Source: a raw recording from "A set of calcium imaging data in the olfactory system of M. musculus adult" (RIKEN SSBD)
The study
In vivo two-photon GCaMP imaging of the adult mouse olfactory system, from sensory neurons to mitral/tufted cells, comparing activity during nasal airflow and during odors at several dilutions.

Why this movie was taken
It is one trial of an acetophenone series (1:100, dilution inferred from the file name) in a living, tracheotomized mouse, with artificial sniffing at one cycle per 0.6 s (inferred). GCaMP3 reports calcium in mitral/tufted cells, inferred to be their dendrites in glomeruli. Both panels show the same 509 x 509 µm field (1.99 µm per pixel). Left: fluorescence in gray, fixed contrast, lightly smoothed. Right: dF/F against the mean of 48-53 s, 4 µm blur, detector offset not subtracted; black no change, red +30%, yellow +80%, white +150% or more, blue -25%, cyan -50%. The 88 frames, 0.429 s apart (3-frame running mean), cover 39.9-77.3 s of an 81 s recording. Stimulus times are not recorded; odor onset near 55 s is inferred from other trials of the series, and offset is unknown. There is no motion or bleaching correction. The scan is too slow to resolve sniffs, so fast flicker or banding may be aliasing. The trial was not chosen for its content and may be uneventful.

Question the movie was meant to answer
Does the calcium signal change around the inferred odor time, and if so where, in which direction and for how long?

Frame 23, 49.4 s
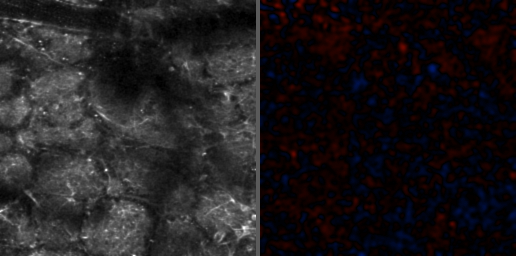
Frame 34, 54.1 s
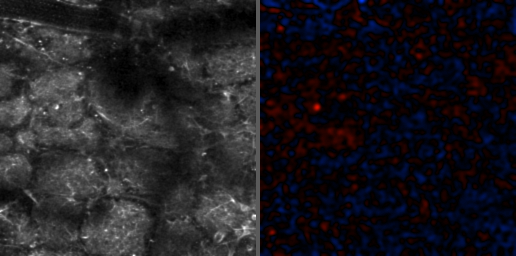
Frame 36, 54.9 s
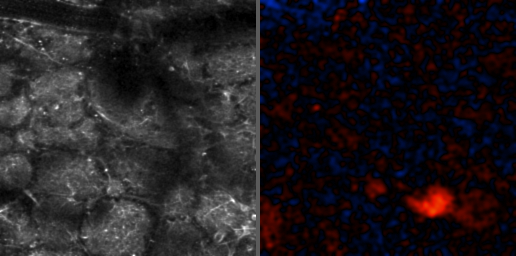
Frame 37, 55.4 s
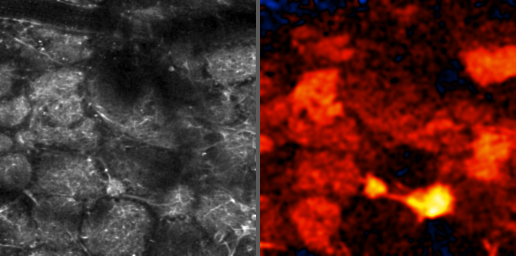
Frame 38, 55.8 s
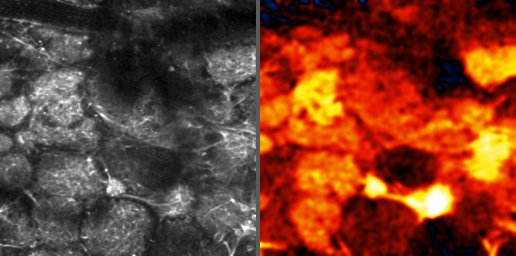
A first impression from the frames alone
A sniff-modulated tuft is briefly raised, then held below baseline with its rhythm lost until about 8 s after odor offset. Seen: the tuft carries an approximately 1.5 s rhythm at rest, rises to about +20% at 56.2 s, crosses baseline near 58.5 s, sinks to about -27% and recovers mostly between 74.3 and 77.3 s. It gets lower, not higher, at the shared fall. Established: a 0.6 s cycle sampled every 0.429 s aliases to about 1.5 s. Inference: acetophenone may remove the airflow drive of these sensory neurons, through desensitization or inverse agonism, or local inhibition may clamp the tuft. The long outlasting of the odor needs a slow process in either case. The summary reports loss of rhythm in all three trials.

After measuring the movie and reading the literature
Odor silences one airflow-driven tuft, outlasting the odor
In three of three acetophenone trials on the same tuft of nerve-cell branches in a mouse's olfactory bulb, its breathing-driven calcium rhythm almost vanished and its calcium signal fell below rest, half recovering only about 8-9 s after neighboring odor responses collapsed; the cause is untested.

The mechanism cannot be tested here: there is no blank, clean-air trial, sensory-terminal recording or stimulus record. What can be tested is the calcium signal, and it repeats in 3 of 3 trials of one tuft, in presumably one animal.

At rest the tuft carries a 0.65 Hz rhythm of about 2%. Within each of three rhythmic regions its phase advances down the image rows in 9 of 9 region-trials, the direction expected if a slow raster aliases a sniff near 0.6 s. The size of the slope is imprecise, so the sniff rate itself is not measured.

When odor arrives the tuft seems to brighten by 25-33%, but its dendritic structure stays at 1.01-1.08 of baseline. Most of the rise is diffuse light from bright neighbors. Structure is more than three standard deviations down by 58.8 s in every trial, reaches 0.40-0.45 by 61-66.5 s and half recovers at 75.6-76.9 s. The extra fall near 67 s, when many responses collapse together, is mostly haze being withdrawn. The rhythm falls to 0.16-0.32%, below background in 5 of 6 windows. Loss in both windows occurs in all 6 tuft tiles in every trial, against 0 of 26, 3 of 39 and 0 of 38 rhythmic tiles elsewhere. The large lower-center glomerulus keeps its rhythm in 6 of 6 windows, so airflow did not stop.

Several results narrow the claim. An upper-right patch is also suppressed and loses rhythm during odor, but rebounds when the others fall. Another patch dims, and in trial 4 the area left of the tuft dips as deeply. The lower-center structure ends at 0.76-0.85. Rhythm had measurably returned by the end in only 1 of 3 trials. Suppression is thus not unique; its long persistence in this tuft is the distinctive part.

Could processing do this? The 3-frame mean shrinks the rhythm equally throughout and cannot remove it selectively. Unsubtracted offset and haze distort the percentages, but the structural slope resists both. The excerpt ends before full recovery. Lateral motion is at most 0.2 pixel; a purely axial shift lacks an independent control.

Odor suppression of sniff-driven activity is the best description. Sensory inhibition and local inhibition are about equally likely causes: PMC8059884 supports lost excitatory input, but in anesthetized mice finds calcium suppression commoner than glutamate suppression, and the rebounding patch suggests circuit inhibition. The nearest opened paper, PMC3578271, already has odor-inhibited glomeruli, with cells that resume firing rapidly. Left as new is the long silence together with loss of the airflow rhythm. The probable source, Iwata 2017, was unreadable and may plot these trials.

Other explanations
1. Interglomerular, periglomerular or centrifugal inhibition, 0.4. For: many strongly excited neighbors; UR2 is suppressed and rebounds at offset, as released inhibition would. Against for this tuft: half recovery comes 8-9 s after the shared fall, and loL keeps its rhythm.
2. Sensory desensitization or depolarization block, 0.12. For: slow recovery. Against: no convincing excitation first, though a 6-8% structural rise in trials 5 and 4 (about 1-1.3 s.d.) is not excluded.
3. Focus change, motion, bleaching, 0.04. Against: lateral shift <=0.2 px, reversible, tuft-selective, 3 of 3. Axial shift has no independent channel.
4. Rhythm loss from aliasing, 0.02. Against: loL keeps the same frequency in the same frames.
5. Rhythm loss only from dimming or indicator nonlinearity, 0.05. Rescaled to remaining structure it is still only 0.4-0.65%, but low calcium could hide a weaker rhythm.
6. Haze or processing artefact creating the dip, 0.03. Mean, surround-subtracted and structural measures agree.

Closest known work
Nearest: PMC3578271 Homma 2013 (opened): odor-inhibited glomeruli and continuously active juxtaglomerular cells, median -88% firing. Same: odor silences ongoing activity. Differs: cells rapidly resumed firing after odor, some with rebound; 2 s pulses. UR2 here resembles that pattern; the tuft does not.
PMC8059884 (opened): suppressed M/T glomerular calcium, often with suppressed glutamate. Differs: shorter odors, suppression scored to 0.5 s after offset, no loss of airflow rhythm in the passages read.
PMC11908152 (opened): two-photon M/T glomeruli in awake mice, acetophenone among the odors, some purely suppressed. Differs: about concentration.
PMC6597857 (opened): artificial inhalation, clean-air responses and inhalation-linked suppression. Differs: 0.25 Hz, inhalation-triggered averages.
PMC13116878 (opened): airflow-driven basal glomerular activity; cites Iwata 2017.
PMC7335155 (opened): antagonism in sensory neurons; cites Inagaki 2020 (not opened).
PMC4585128 (opened): minutes-long habituation after 30 s odor; not a below-baseline dip.
PMC3610170 (opened): sniff-modulated M/T glomeruli; no matching after-effect in the passages read.
LEFT AS NEW: the long silence joined to loss of the airflow rhythm in one tuft.

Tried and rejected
Brief excitation of the tuft: mostly haze (structure 1.01-1.08). Further inhibition at offset: mostly haze withdrawn. Rhythm alone predicts the dip: no, loL and UR are rhythmic at rest without it. Tuft as the only suppressed place: rejected, UR2 and r168 also fall, and the first-responder region ends low (structure 0.85/0.75/0.6). Tuft as the deepest dip: true for the six deepest 16-px tiles in main and trial 5, not in trial 4. loL is not unchanged: structure 0.76/0.85/0.77 after the fall. UR loses measurable rhythm after the fall too, though that window contains its own decay. Sniff rate from row phase: too imprecise.

